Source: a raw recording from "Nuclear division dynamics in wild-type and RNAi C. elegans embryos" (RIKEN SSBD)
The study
A collection of 3D time-lapse recordings of early C. elegans embryos, either wild type or with one gene silenced by RNAi, made to measure nuclear division dynamics.

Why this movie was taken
It is one recording of many, not chosen for what it shows, so it may be uneventful. The gene silenced is ucr-1 (F56D2.1); from general knowledge, not the record, it encodes a subunit of mitochondrial respiratory complex III. Imaging is label-free DIC: there are no fluorescent markers, and contrast comes from differences in refractive index. The six panels are six focal planes of the same embryo, 3.5 µm apart, in reading order (top row, then bottom row), so a nucleus can pass from one panel to the next. They are not six embryos. There are 180 frames, 40 s apart, from 0 to 119.3 min; time since fertilisation is not recorded. The stated scale is 0.158 µm per pixel. Anterior is not marked, and no clock or label is visible in the frames supplied. Each frame was shrunk and divided by its median brightness, so overall brightness changes over time cannot be interpreted. In this copy 23 frames are missing and appear black; these are not biological events. The RNAi delivery method and knockdown efficiency are not given.

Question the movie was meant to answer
When and where do nuclei divide in an early embryo after ucr-1 RNAi, and do the timing, position or orientation of divisions differ from wild type?

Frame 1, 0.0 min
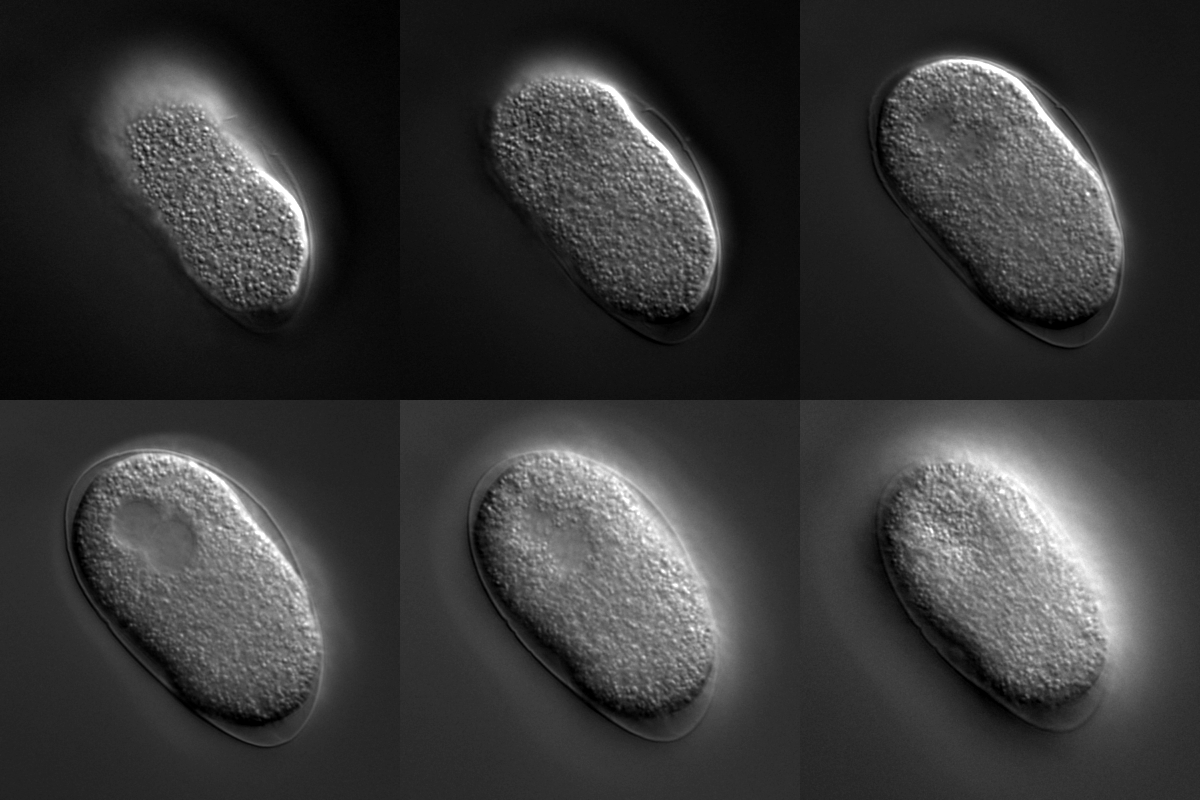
This is a single-cell C. elegans zygote inside its eggshell, its cytoplasm packed with yolk granules and other organelles that give DIC its grainy texture. Nuclei exclude these granules and appear as smooth areas. Normally the oocyte pronucleus migrates to meet the sperm pronucleus in the posterior. The joined pair and its centrosomes then move to the centre and rotate onto the long axis, and the spindle shifts posteriorly, so the first division makes a larger AB and a smaller P1, which divides later.

Depleting UCR-1 should weaken complex III and so respiration, which might slow these ATP-dependent steps. The recording tests whether the timing, position or orientation of divisions changes, though maternally supplied mitochondria could buffer the loss.

The zygote is still undivided, with no membrane crossing it. A bilobed, granule-free area lies off-centre in the middle planes, probably the two pronuclei just meeting, before centration. If so, that end is posterior. The shallow indentation of the cortex, clearest in the upper planes, fits a pseudocleavage furrow, the transient actomyosin ingression that accompanies polarization, and supports this stage. A single lobed pronucleus remains possible; later movement should decide. Nothing here yet reveals an RNAi effect.

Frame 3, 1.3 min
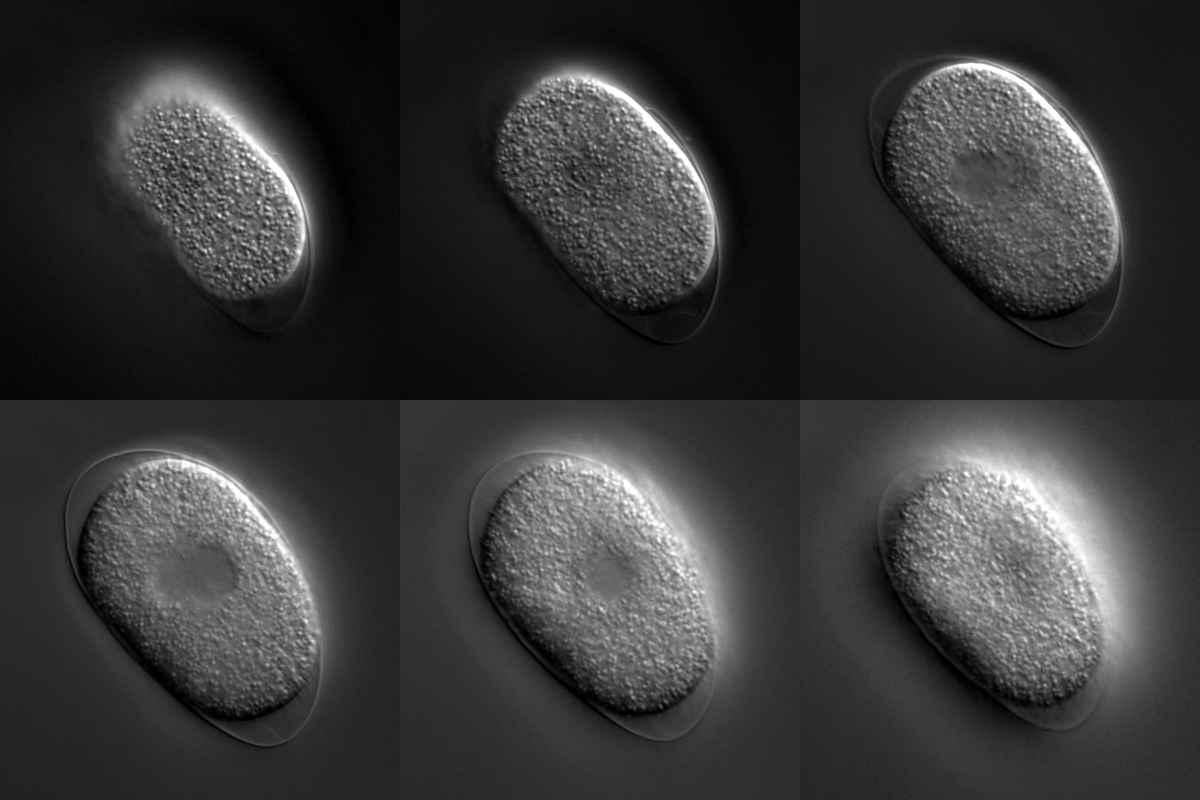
The joined pronuclei are centring. Over 80 s the granule-free area moves from near the presumed posterior end almost to the middle of the zygote, roughly 8 µm at the stated scale, while the eggshell stays put. This supports the earlier reading of meeting pronuclei over a single lobed one. In wild type, dynein pulls on microtubules from the sperm-derived centrosomes to drive this move. The pair's smooth outline suggests the nuclear envelopes are still largely intact. It shifts sideways between the middle planes, so the pronuclei probably lie at different depths, and alignment of the centrosomes with the long axis cannot be judged.

The cortex relaxes over the same period: the pseudocleavage indentation flattens mostly within the first 40 s, and the cell shortens and rounds, opening wider gaps inside both ends of the shell. Local actomyosin contraction is probably dispersing. Centration clearly proceeds despite the RNAi, so there is no obvious block, but a subtle delay would need wild-type comparison.

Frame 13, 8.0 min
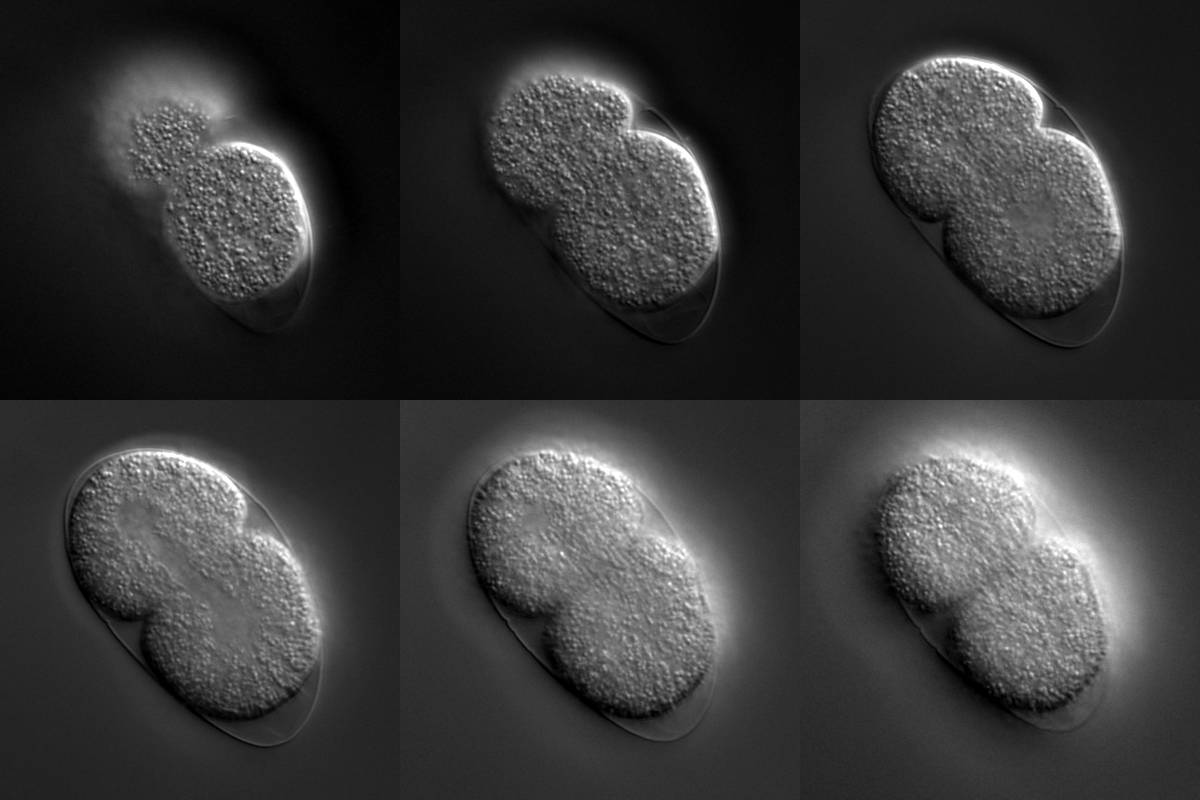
The zygote has gone through mitosis and is now in cytokinesis. Pronuclei are still visible as a smooth central area at 3.3 min. By 6.7 min it is gone, replaced by two granule-poor zones joined by a narrow band along the long axis. Nuclear envelopes therefore broke down between these times, and the spindle was probably in anaphase by 6.7 min. Its alignment implies the centrosomes had rotated, though the turn itself is not seen.

The furrow cuts in fast: absent at 6.7 min, it is deep on both sides by 8.0 min, probably driven by a RhoA-activated actomyosin ring. The middle planes still show a cytoplasmic bridge, so division is incomplete. The cell also lengthens, filling the gap at the presumed posterior end.

That end holds the smaller aster zone and a slightly smaller cell, as expected of P1, supporting the assigned polarity, although the embryo's tilt complicates size comparison. Spindle orientation and cleavage look broadly normal despite ucr-1 RNAi; a small timing defect remains possible.

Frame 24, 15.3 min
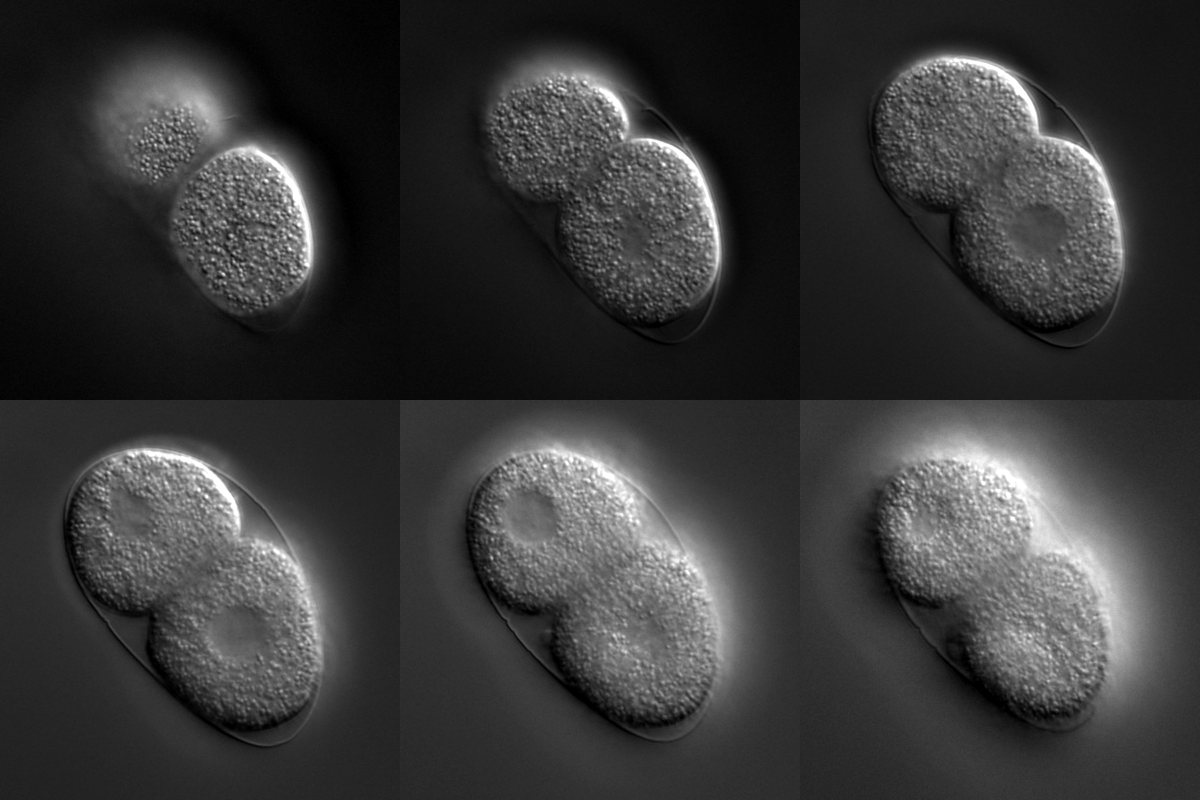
The embryo completes its first cytokinesis and enters the two-cell cell cycle. The cytoplasmic bridge still visible at 9.3 min gives way to a continuous boundary by 10.7 min, fitting ring closure, although DIC cannot show abscission. Irregular granule-poor zones become rounded nuclei by about 12 min, and the nuclei then enlarge and gain sharper borders by 15.3 min. Nuclear envelopes have therefore probably reassembled around decondensing chromatin, with nuclear import driving growth.

The presumed P1 nucleus sits away from the AB–P1 contact, while the AB nucleus is more central, which fits the assigned polarity. The two nuclei lie at different depths, consistent with the embryo's tilt.

The cortex near the contact bulges and folds at 12.0–12.7 min, then smooths by 15.3 min, probably from transient actomyosin contractility. AB also extends into the gap at its end of the shell.

Both nuclei remain intact, so the AB–P1 division asynchrony cannot yet be judged. Division and nuclear rebuilding clearly proceed despite ucr-1 RNAi.

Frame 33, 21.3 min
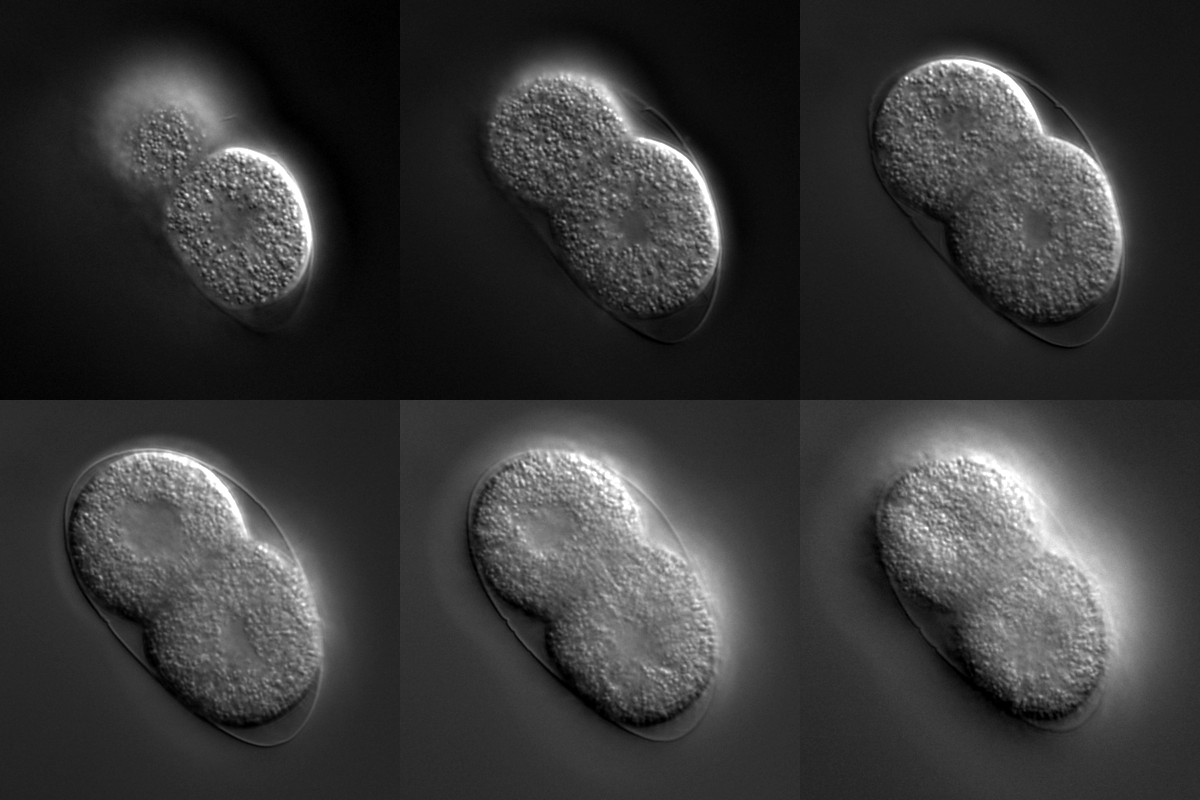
AB enters mitosis ahead of P1, as expected from their normal asynchrony. AB's nucleus is still round and well bordered at 19.3 min, fades by 20.0 min and is gone by 21.3 min, so its envelope has probably broken down. Small granule-poor areas now lie almost one above another through most planes, suggesting that the spindle and its asters point largely along the viewing axis. That would place AB's spindle transverse to the embryo's long axis, as in wild type, but neither poles nor chromosomes are resolved.

P1's nucleus moves about 4 µm towards the cell centre, mostly between 16.0 and 18.7 min, and rises about one plane. Dynein pulling on centrosomal microtubules probably drives this centring, which normally accompanies rotation. Its smooth area persists but loses its crisp, round outline by 21.3 min; P1 may be nearing envelope breakdown.

The notches between the cells become shallower, probably as their contact broadens. Mitotic order and AB orientation look normal despite ucr-1 RNAi.

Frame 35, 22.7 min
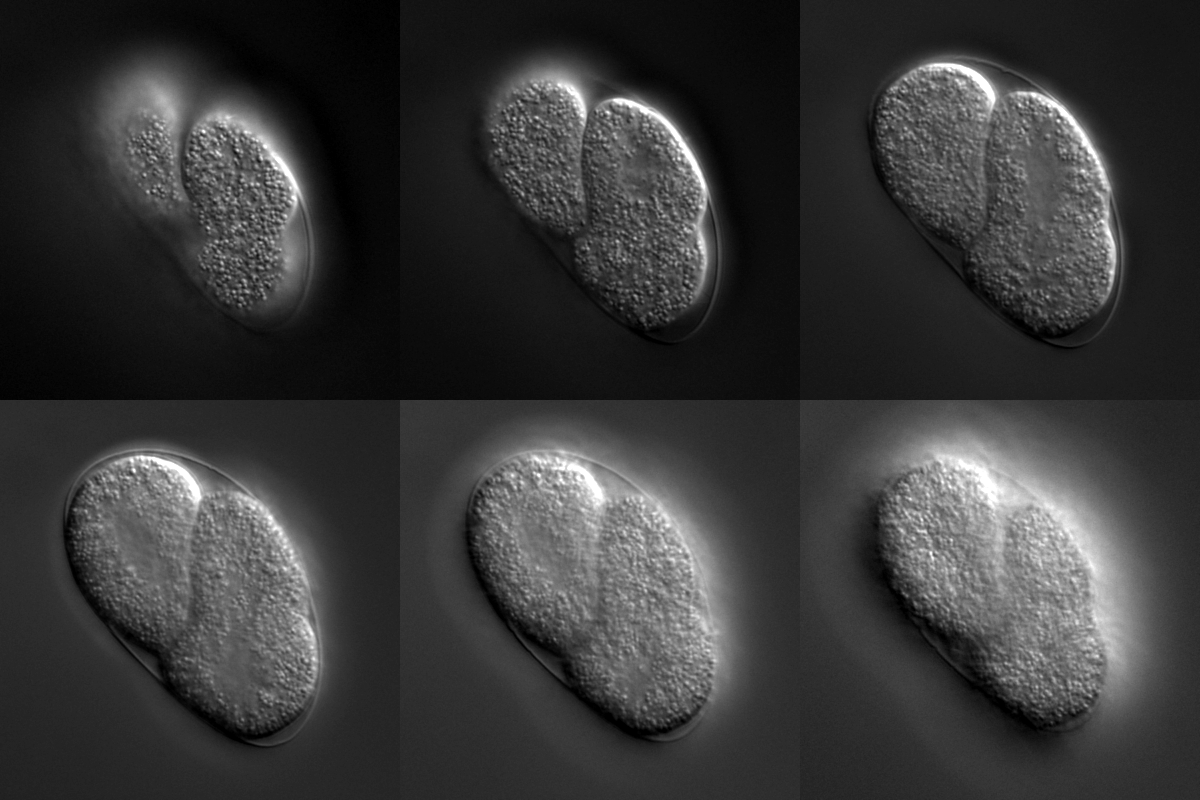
AB goes through anaphase and begins cytokinesis, and its elongation rearranges the embryo. At 21.3 min AB was round, with its granule-poor area stacked through the planes. By 22.7 min it is long and waisted, with one granule-poor zone near P1 in the upper planes and another toward the anterior end in the deeper ones. The spindle has therefore tilted away from the viewing axis, probably because the lengthening cell is confined by the eggshell. In wild type, similar skewing pushes one daughter posteriorly, separating ABp from ABa and making the dorsal–ventral axis visible.

The AB half beside P1, presumably future ABp, has slid along P1's flank, turning their contact oblique and pressing P1 into an oval. Furrows indent AB on both sides, but cytoplasm still connects the halves.

P1's smooth area becomes longer and more diffuse, so its envelope has probably broken down, although its spindle is unresolved. P1 still lags AB, with no obvious ucr-1 RNAi defect.

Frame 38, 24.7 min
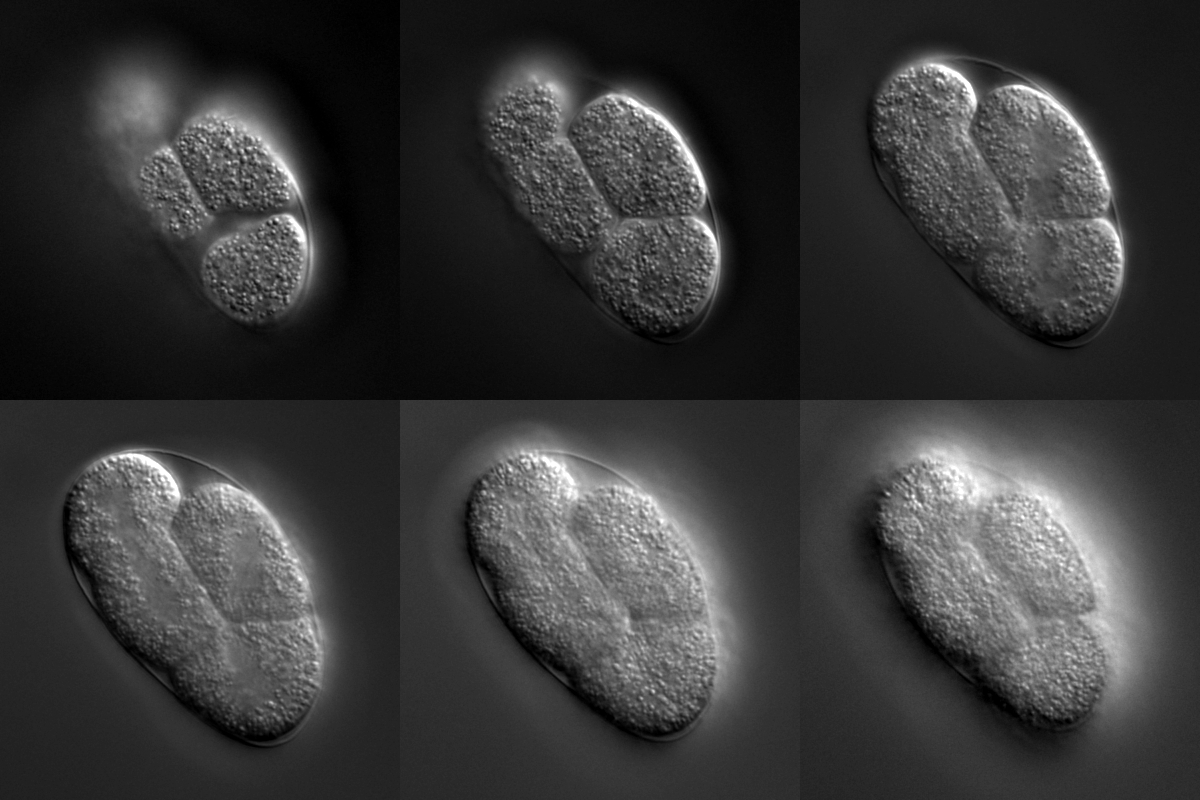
AB completes its visible cleavage while P1 goes through anaphase and begins to furrow. By 24.0 min a boundary separates the AB daughters, though the middle planes still show cytoplasmic continuity near their inner corner. By 24.7 min the boundary is continuous in most planes and the daughters flatten against each other. Their granule-poor centres have no crisp nuclear outline yet, so envelopes are probably only starting to reform.

P1 stretches along the flank of both AB daughters, and its granule-poor zone lengthens with it, suggesting an anaphase spindle along the cell's long axis. A slight notch at 24.0 min deepens by 24.7 min on the side facing presumed ABp, nearer the posterior end. It is probably an off-centre cleavage furrow that will give a larger EMS and a smaller P2, although pressure from ABp may shape it.

P1 furrows roughly 2 min after AB, so asynchrony and the perpendicular division axes persist despite ucr-1 RNAi, producing a rhomboid arrangement much like wild type.

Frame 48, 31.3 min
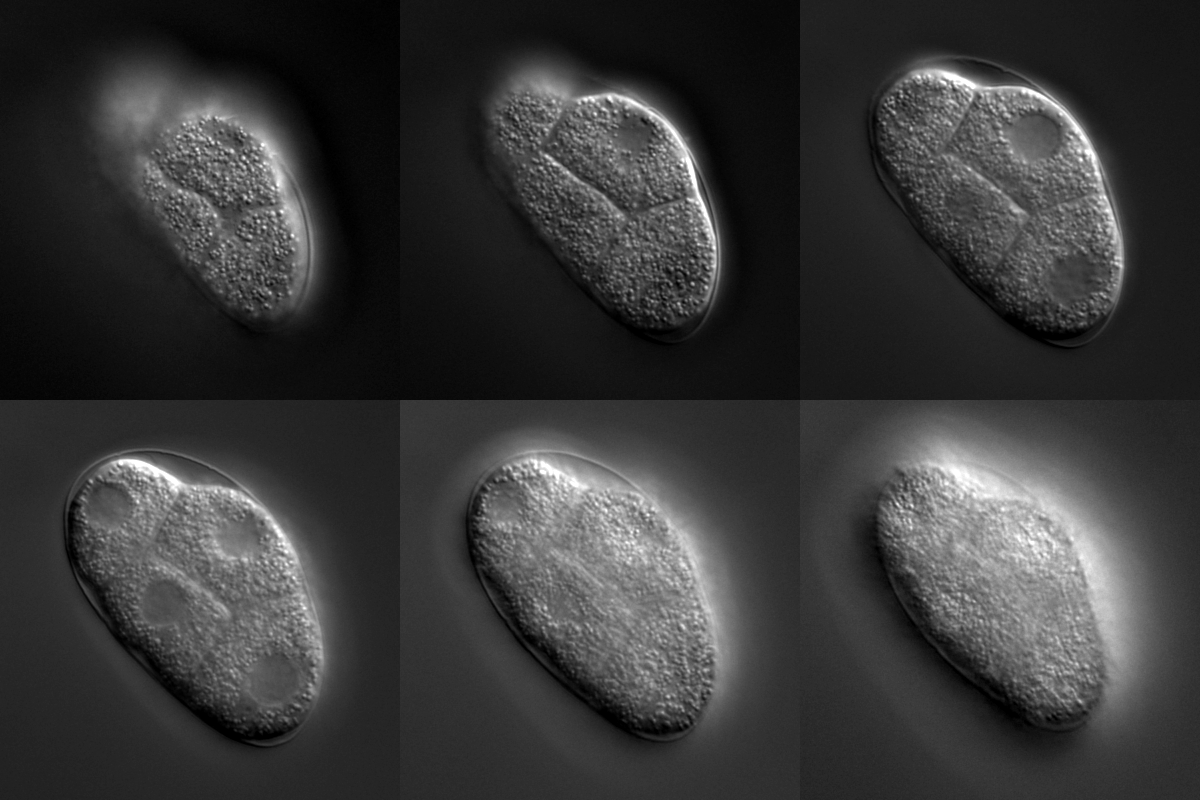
The embryo reaches the four-cell stage and all four cells enter interphase. P1's off-centre notch becomes a continuous boundary in the middle planes by 26.0 min, confirming a cleavage furrow and leaving a small, round P2 beside a longer EMS. This unequal outcome fits normal P1 polarity.

AB daughter nuclei begin to show at about 26 min and are distinct by 28.0 min. EMS and P2 nuclei sharpen slightly later, and all four are round and bordered by 31.3 min. The lag probably carries over from P1's later mitosis.

The AB daughters' upper surfaces fold and bulge from 26.0 to 28.0 min, then smooth by 30 min, probably reflecting another burst of cortical contractility after cytokinesis. Between 30.0 and 31.3 min P2 flattens against ABp and the notch between them shallows, so adhesion is probably broadening their contact.

P2 now touches EMS and ABp but apparently not ABa, the arrangement that in wild type lets P2 signal through Wnt and Notch respectively. Signalling itself is invisible here, and no gross ucr-1 RNAi defect appears.

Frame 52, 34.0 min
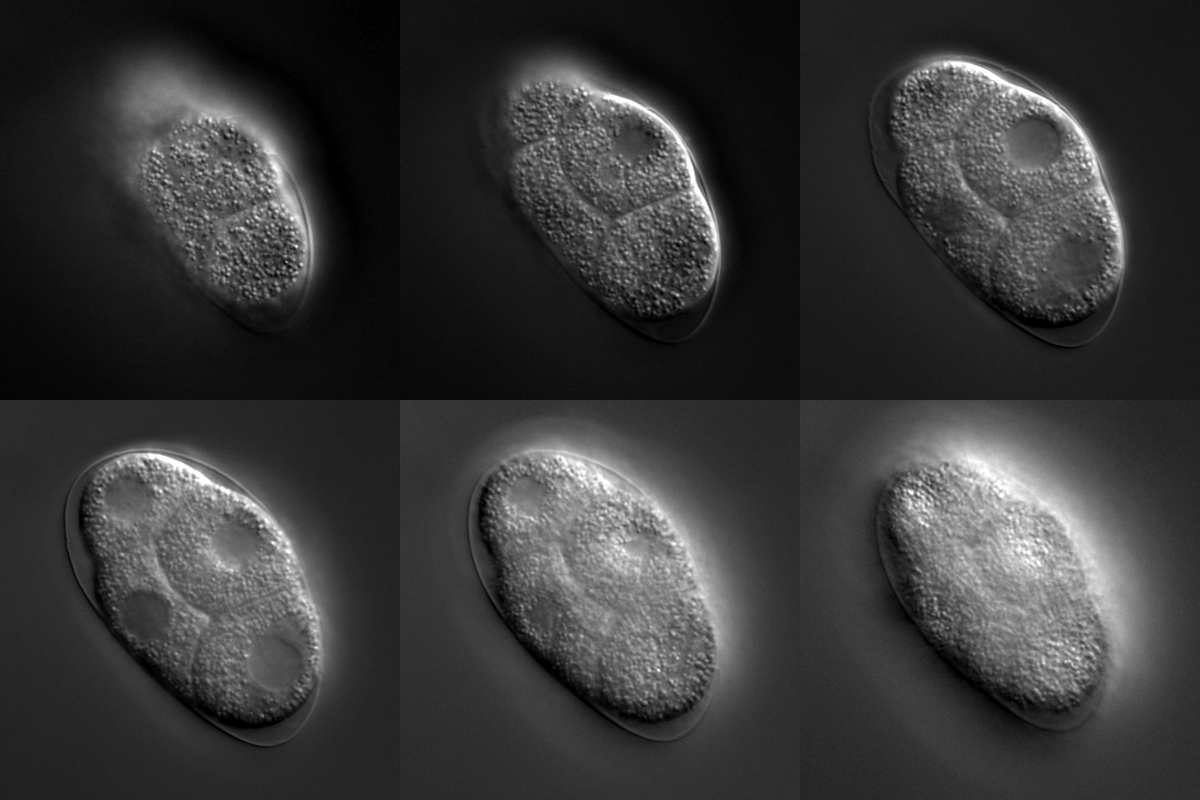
The four cells stay in interphase or early prophase, but their cortical mechanics change. ABp rounds up: its angular borders with ABa and EMS become a single smooth arc by 32.7–33.3 min, bulging into both neighbours and bending EMS into a crescent. The likely cause is higher tension or internal pressure in ABp relative to its neighbours, perhaps early pre-mitotic rounding, although changing adhesion could also contribute. The embryo pulls inward as a whole: fluid-filled gaps open beyond P2 and beside ABa and EMS, a notch forms between ABa and EMS, and the one between ABa and ABp flattens as their contact broadens.

All four nuclei remain intact, so no cell has reached envelope breakdown. A small granule-free spot beside the ABp nucleus is probably a centrosome enlarging before mitosis. The EMS nucleus moves outward, away from ABp, perhaps displaced by the bulge. P2 still contacts ABp and EMS, and nothing clearly suggests a ucr-1 RNAi arrest.

